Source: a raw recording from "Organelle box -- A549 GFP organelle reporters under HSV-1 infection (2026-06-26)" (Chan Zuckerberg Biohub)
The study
Live human A549 lung adenocarcinoma cells, each well carrying one GFP-tagged organelle marker, are left uninfected or given mCherry-tagged herpes simplex virus 1 (HSV-1) at MOI 3 and imaged on a spinning-disk confocal.

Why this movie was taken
It is one of 32 infected fields (wells B1, C1) for the NPM1 marker, alongside 9 uninfected fields (well A1); it was not chosen for what it shows and may be uneventful. Four panels of one field: top left, GFP-tagged NPM1 (nucleolus marker), maximum projection that may not span the cells' whole depth; top right, label-free phase, one plane; bottom left, viral mCherry, which fills infected cells, one plane; bottom right, Hoechst (DNA), one plane. Seven frames at 0, 3, 6, 9, 12, 15 and 18 h after virus was added; 0.352 µm per pixel. Fluorescence is reduced in size and shown with fixed contrast and gamma 0.7; the brightest parts can saturate. Bleaching, drift and focus are uncorrected. Cells can move, divide or detach unseen between frames.

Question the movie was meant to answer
Do the NPM1 marker, the DNA stain, the viral signal and cell shape change over 18 h after HSV-1 is added, and if so when and in which cells?

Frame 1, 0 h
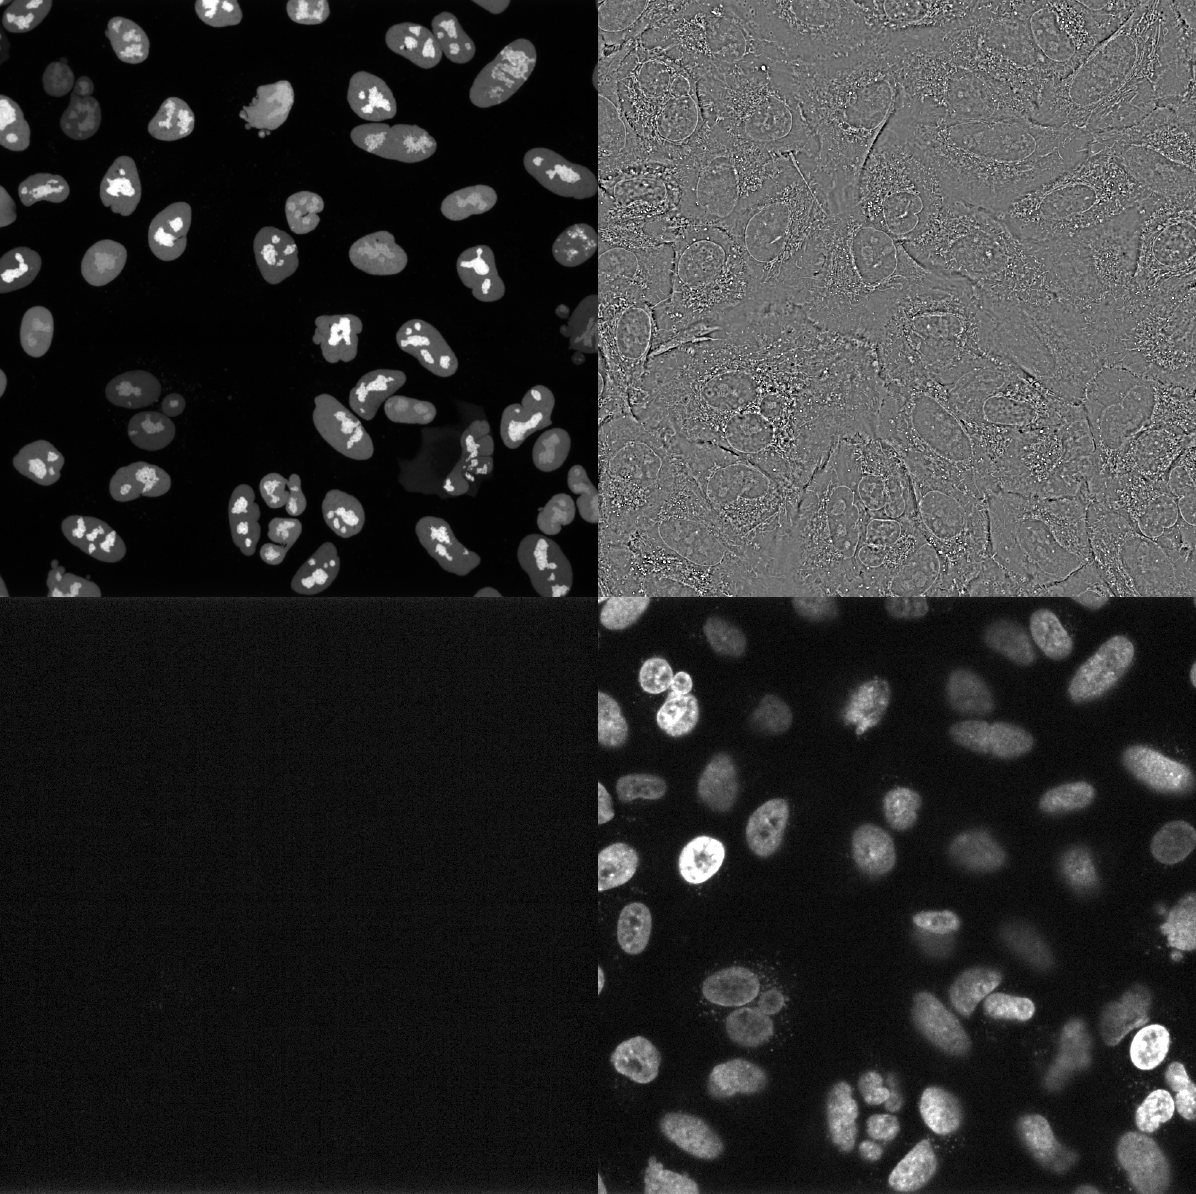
These A549 cells make ribosomes in their nucleoli, liquid-like bodies built around rDNA. NPM1 concentrates in the outer granular layer, where ribosomal subunits mature, and exchanges with the nucleoplasm, so its distribution reports nucleolar organisation. HSV-1 delivers its genome through nuclear pores, then transcribes and replicates it in the nucleus. In other studies, growing viral replication compartments push host chromatin to the nuclear edge, and nucleolar proteins, including NPM1, disperse. The experiment asks whether and when that happens here, with mCherry reporting viral gene expression.

At 0 h no cell shows mCherry above background, as expected before viral proteins are made. The cells are flat, spread and nearly confluent, and most nuclei hold one to several bright, irregular NPM1 bodies over a dimmer nucleoplasmic pool, consistent with active nucleoli.

The starting population is not uniform. Several nuclei are lobed or fragmented with micronuclei, probably from earlier division errors. A few already have diffuse NPM1, including some of the nuclei brightest for Hoechst, perhaps stressed cells with reduced rRNA synthesis. One cell also has faint NPM1 outside its nucleus. Because these features precede viral expression, diffuse NPM1 or a misshapen nucleus alone cannot be taken later as proof of infection.

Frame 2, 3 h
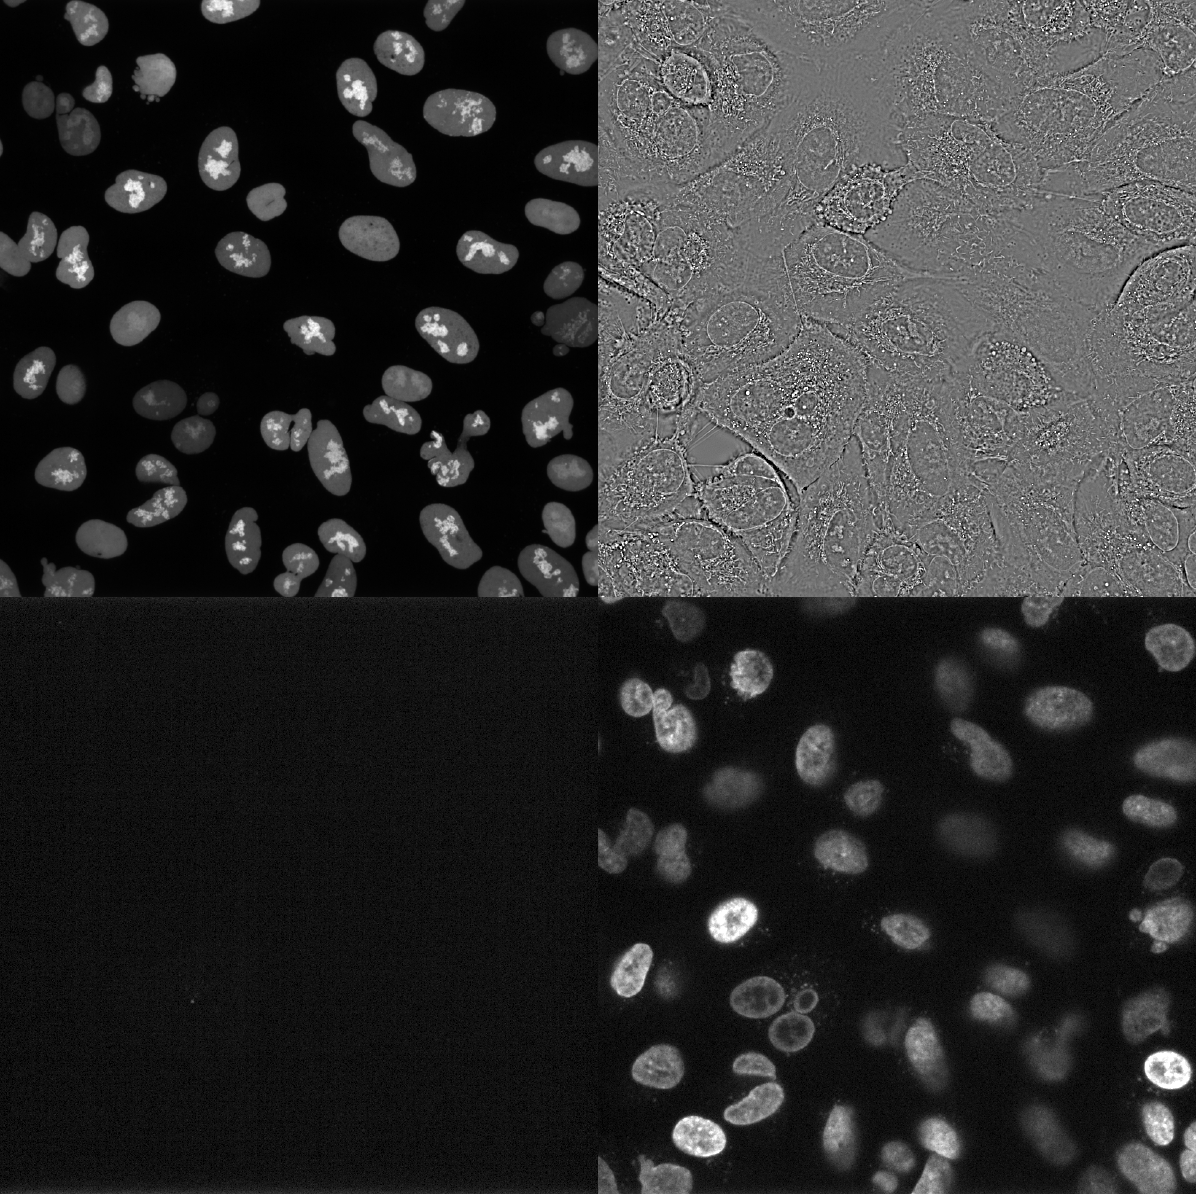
Viral expression is just becoming detectable in one cell. A very faint mCherry haze, absent at 0 h, fills the spread cell that holds two NPM1-dim nuclei and a micronucleus; no other cell is above background. The same three nuclei are already remodelled: Hoechst has drawn into rims around dimmer centres, while their NPM1 bodies shrink and fade. This fits young replication compartments displacing host chromatin, although no viral DNA label tests it.

Nucleolar organisation is also changing in mCherry-negative cells. A large nucleus near the centre, which held an NPM1 network at 0 h, is now almost uniform and peppered with small dark spots, and its smaller neighbour has become diffuse. Many other nucleoli look more ragged and finely divided, suggesting a loosening granular layer. Uninfected fields of this experiment keep nearly all their NPM1 bodies at this time, so early infection is a likely cause, but the spots themselves are unidentified.

The NPM1 outside the lobed nucleus is gone. Uninfected fields show a similar disappearance, as expected if NPM1 re-enters a nucleus rebuilt after mitosis. A small gap has opened, but most cells remain spread.

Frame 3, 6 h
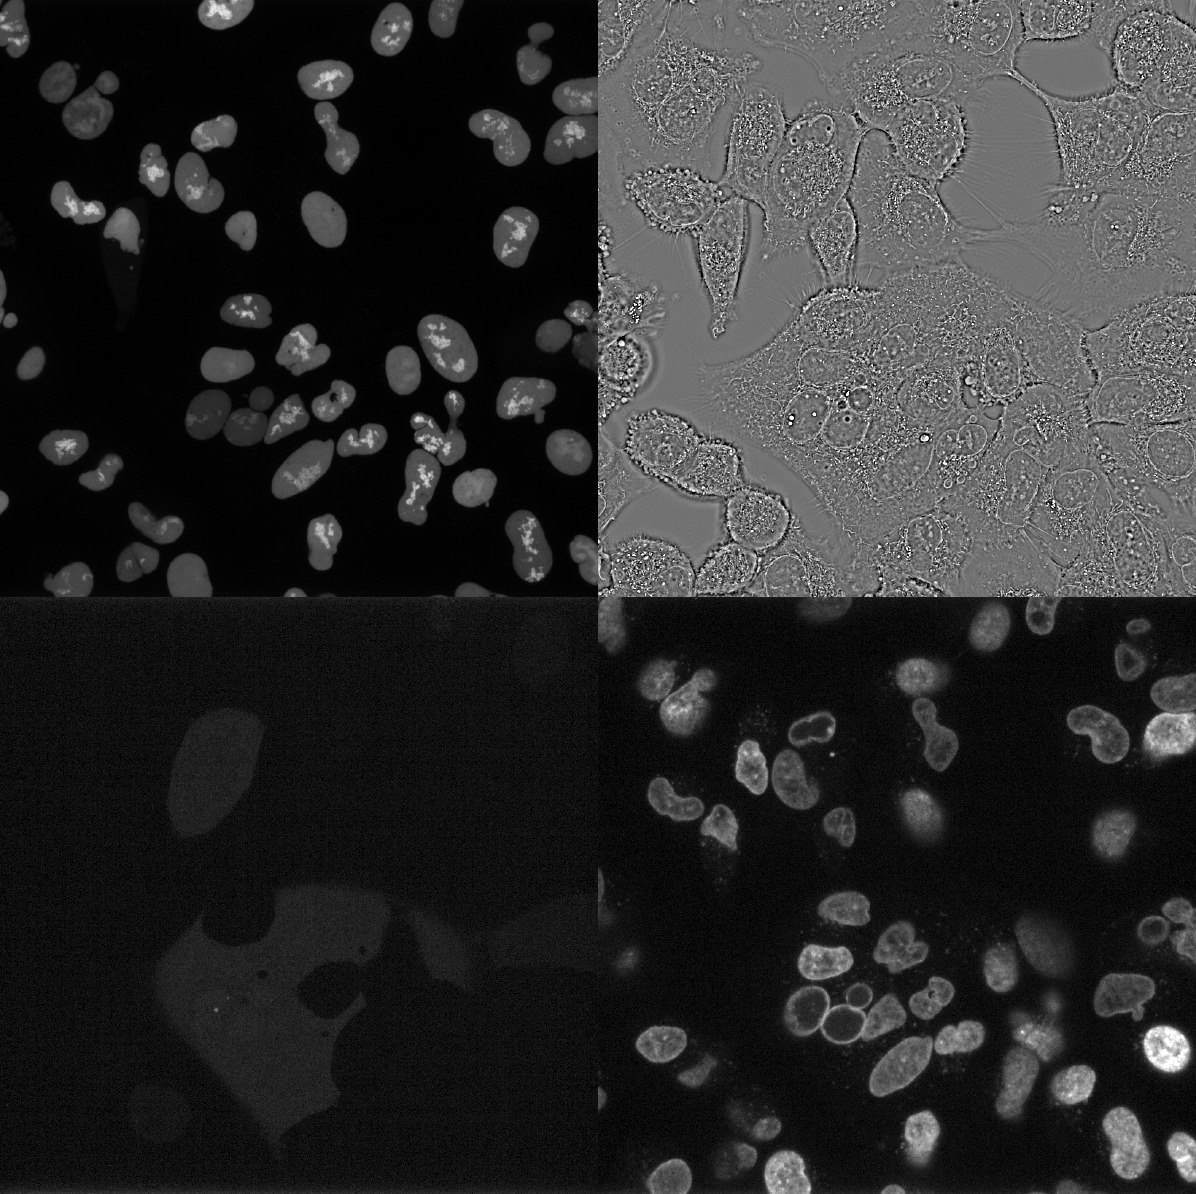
HSV-1 reporter expression is now plain and has spread. The haze that filled one cell at 3 h has become a clearly mCherry-positive, multinucleate area more than three times as large, and one oval cell and a few dimmer cells are newly positive. The area's mCherry is nearly even around several nuclei, with no clear boundaries between them. The original cell's three NPM1-dim nuclei now share it with much brighter nuclei, so virus-driven fusion with neighbours is the likeliest explanation, though the joining itself fell between frames.

In this area, the dim paired nuclei and micronucleus are hollow, with Hoechst confined to thin rims. This fits host chromatin displaced by viral replication compartments. Yet the paired nuclei and some neighbours retain fragmented NPM1 bodies, so nucleolar dispersal is not complete once the reporter is visible. The diffuse central nucleus still lacks detectable mCherry and has lost most of its dark spots, so what those spots were stays open.

Many cells have retracted, opening gaps, including mCherry-negative ones. One spindle-shaped, mCherry-negative cell has NPM1 in its cytoplasm, perhaps from nuclear leakage.

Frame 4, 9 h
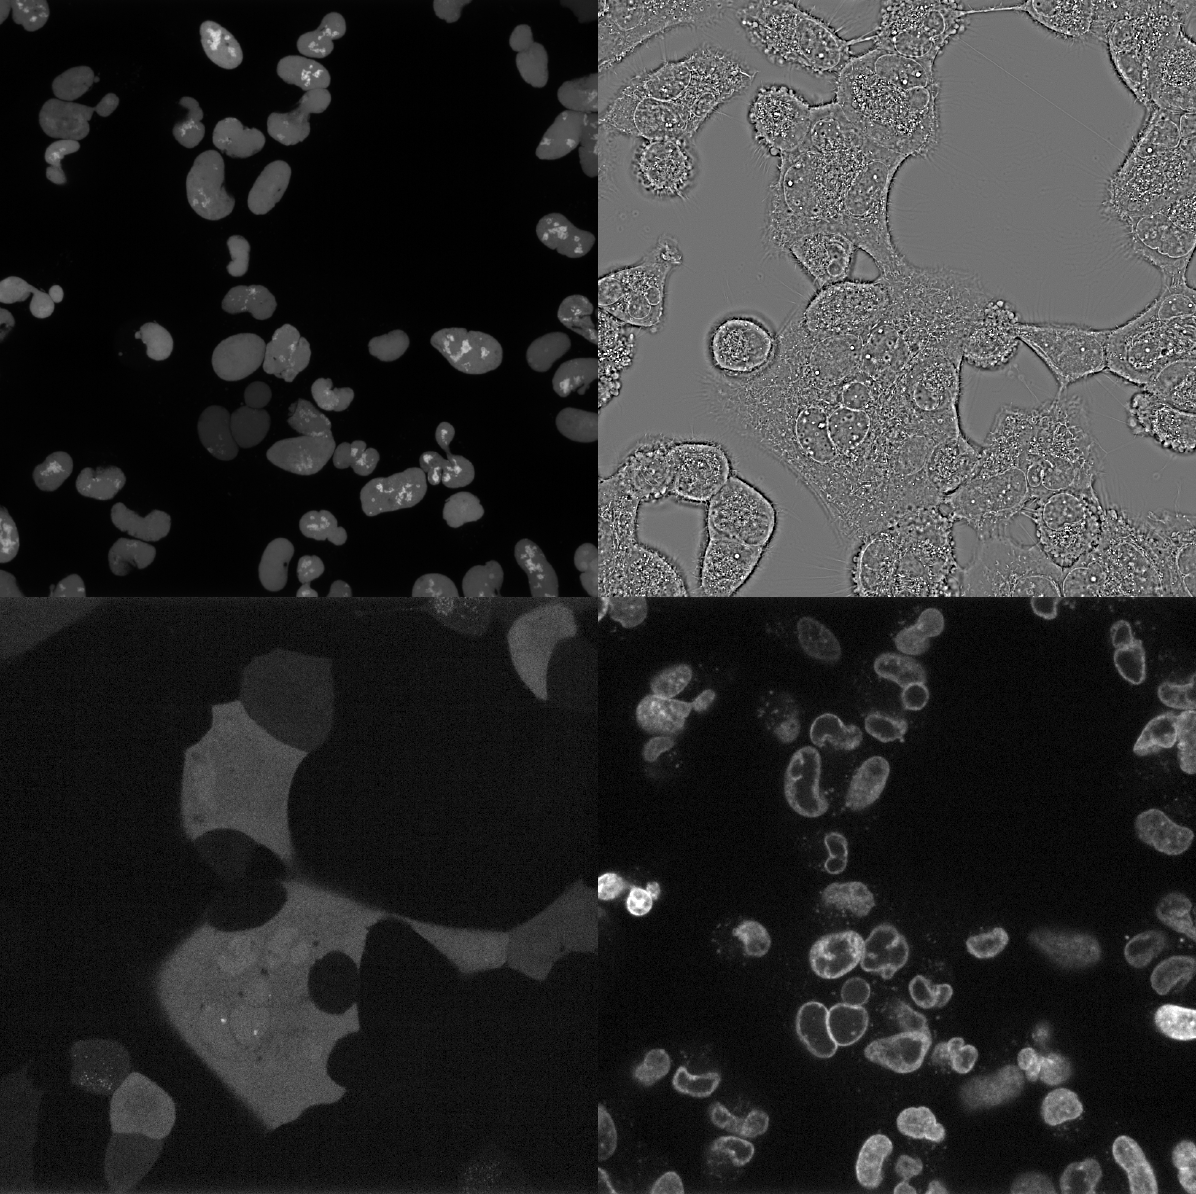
Viral expression is rising and spreading through the population while nucleolar NPM1 disperses, though not in step. The multinucleate area and the former oval cell have much brighter mCherry, and new positive cells appear at different levels, probably reflecting different infection onsets. Sharp mCherry steps between touching cells show that neighbours do not all share cytoplasm. The oval cell's domain now includes a second nucleus, probably the formerly mCherry-negative diffuse one. mCherry around it matches that around the bean-shaped nucleus, with no boundary between them, so fusion is likely, though unseen between frames.

In the multinucleate area, the dim paired nuclei have lost nearly all NPM1 bodies, and a lobed neighbour has only small remnants. The oval cell's bean-shaped nucleus likewise shrinks its NPM1 network to specks as Hoechst retreats to a rim with internal clumps, consistent with expanding replication compartments. Yet a large nucleus in the arm tethered to that area keeps bright bodies although mCherry there is almost as strong, so reporter level does not predict immediate dispersal.

Gaps widen further. A rounded, mCherry-negative cell, probably the earlier spindle, still shows faint cytoplasmic NPM1, so rounding is not specific to reporter-positive cells.

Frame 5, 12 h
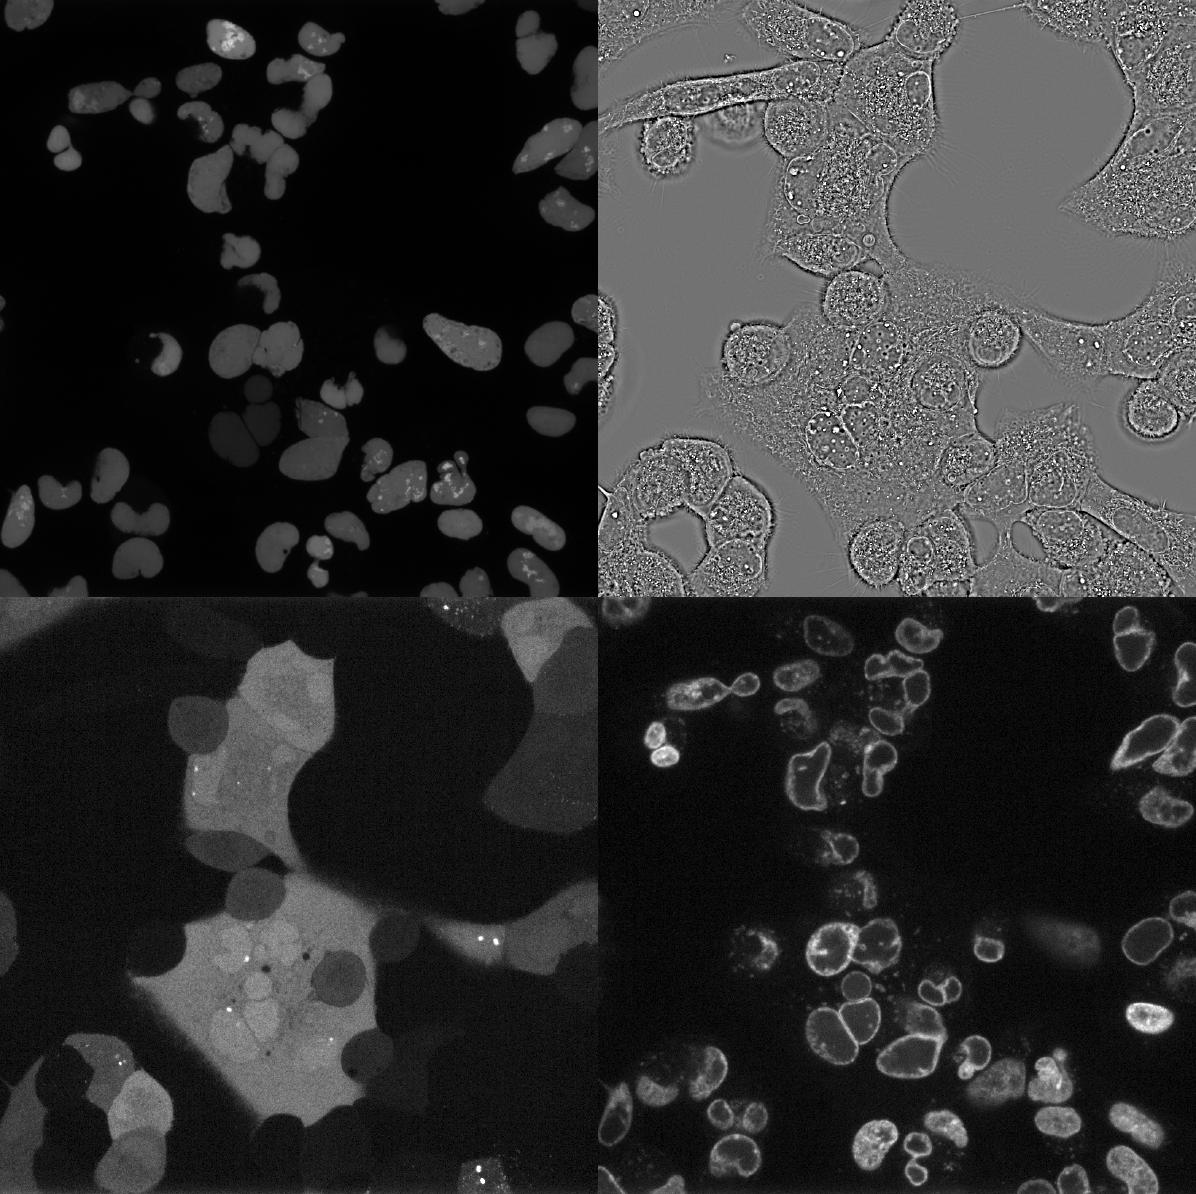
Viral expression and nuclear remodelling are now advancing together across most of the field. mCherry rises in cells already positive and appears in several new ones, including faintly in rounded cells bordering the multinucleate area. In that area, nuclei stand out increasingly above the cytoplasm, so the reporter probably enters them freely or is retained there. Bright mCherry puncta also become more common, most of them overlying nuclei; they may be aggregates, viral assemblies or reporter in vesicles.

NPM1 is now nearly uniform in most nuclei. The large nucleus that kept bright bodies despite mCherry at 9 h has only small specks, so dispersal there followed reporter detection. The bean-shaped nucleus is smooth and hollow, with Hoechst at its rim, consistent with expanding replication compartments. The dim paired nuclei stay hollow without swelling, so chromatin there was displaced within a nucleus of roughly constant size. Cells below and beside the multinucleate area, with little or no mCherry, retain more NPM1 bodies and filled Hoechst. In one early mCherry-positive cell at lower left, a little NPM1 now appears in the cytoplasm.

The bean-nucleus cell and its upper neighbour now have similar mCherry, but a faint boundary persists, so matched expression need not mean fusion.

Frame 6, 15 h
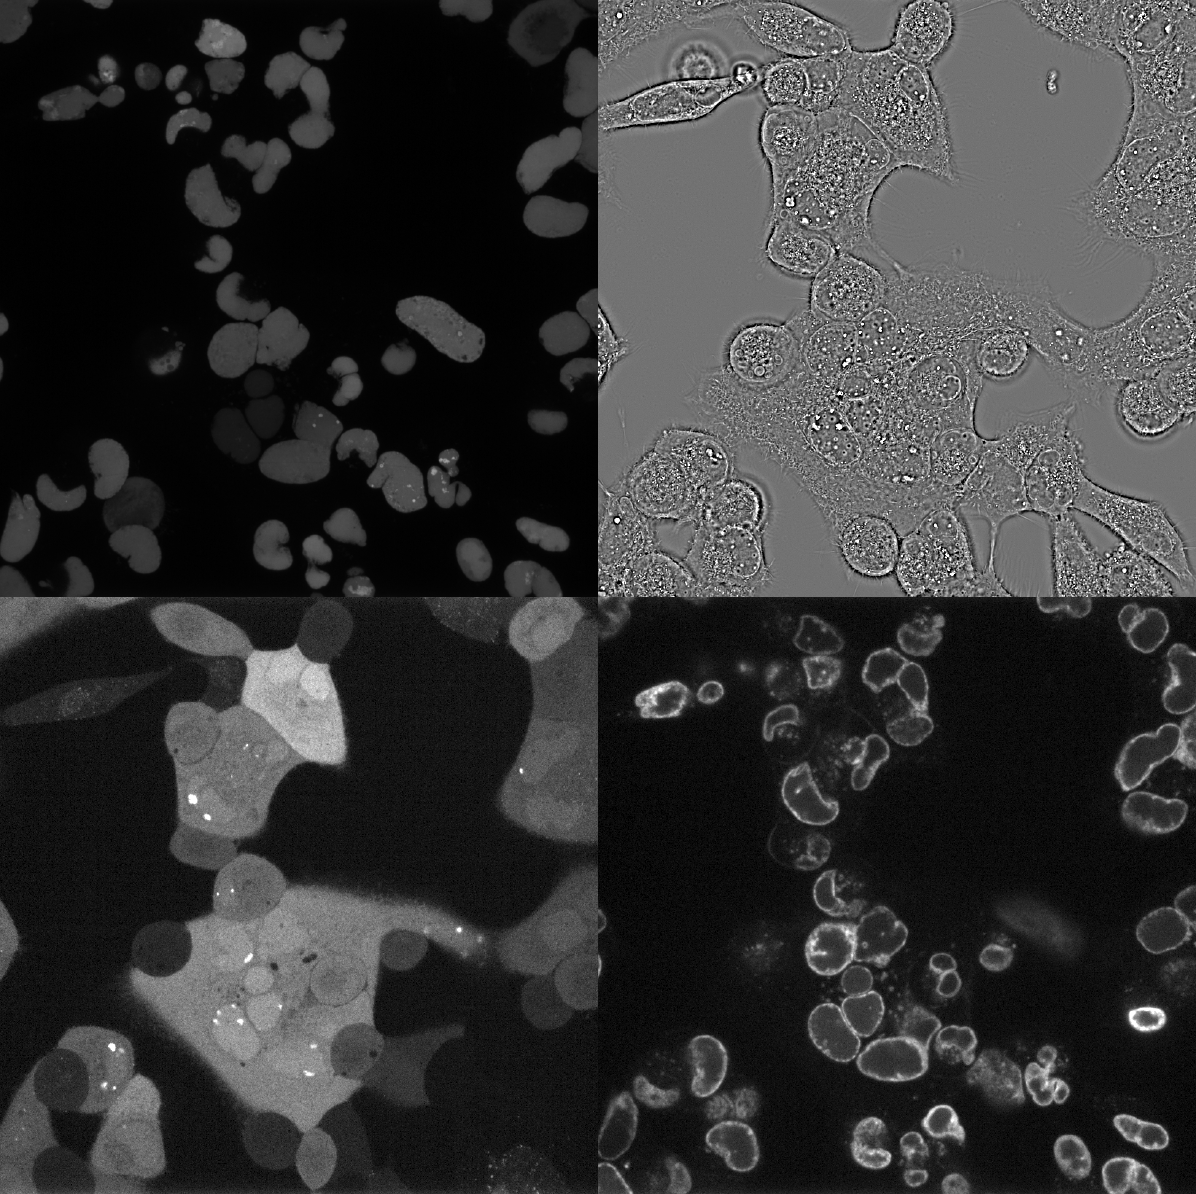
Some infected cells are now losing the barrier or transport that keeps NPM1 in the nucleus. In two cells that were already mCherry-positive, at upper right and lower left, NPM1 mostly nuclear at 12 h now fills the whole cell, and in the upper-right one the nuclei look darker than the cytoplasm. Hoechst still outlines uncondensed nuclei, so this is not mitosis; nuclear-pore or envelope damage, or failed import, could explain it.

Elsewhere NPM1 stays nuclear but loses its bodies: nuclei along the right margin become uniform while a few others keep specks. Hoechst rims mark most nuclei, consistent with replication compartments displacing chromatin. Many nuclei are strongly indented, perhaps bent around crowded cytoplasm. One small nucleus at right shrinks, with intense rim Hoechst, but its outline remains intact.

Viral expression is also spreading into late-reporting cells. The bean-nucleus cell's upper neighbour now far outshines it in mCherry across a sharp border, so these two have not mixed their cytoplasm. A tapered cell above them and several rounded cells have become clearly positive. One rounded cell over the multinucleate area approaches its brightness but keeps an outline, so its own expression could explain this without fusion. mCherry puncta multiply, mostly over nuclei, perhaps as viral assemblies or aggregates.

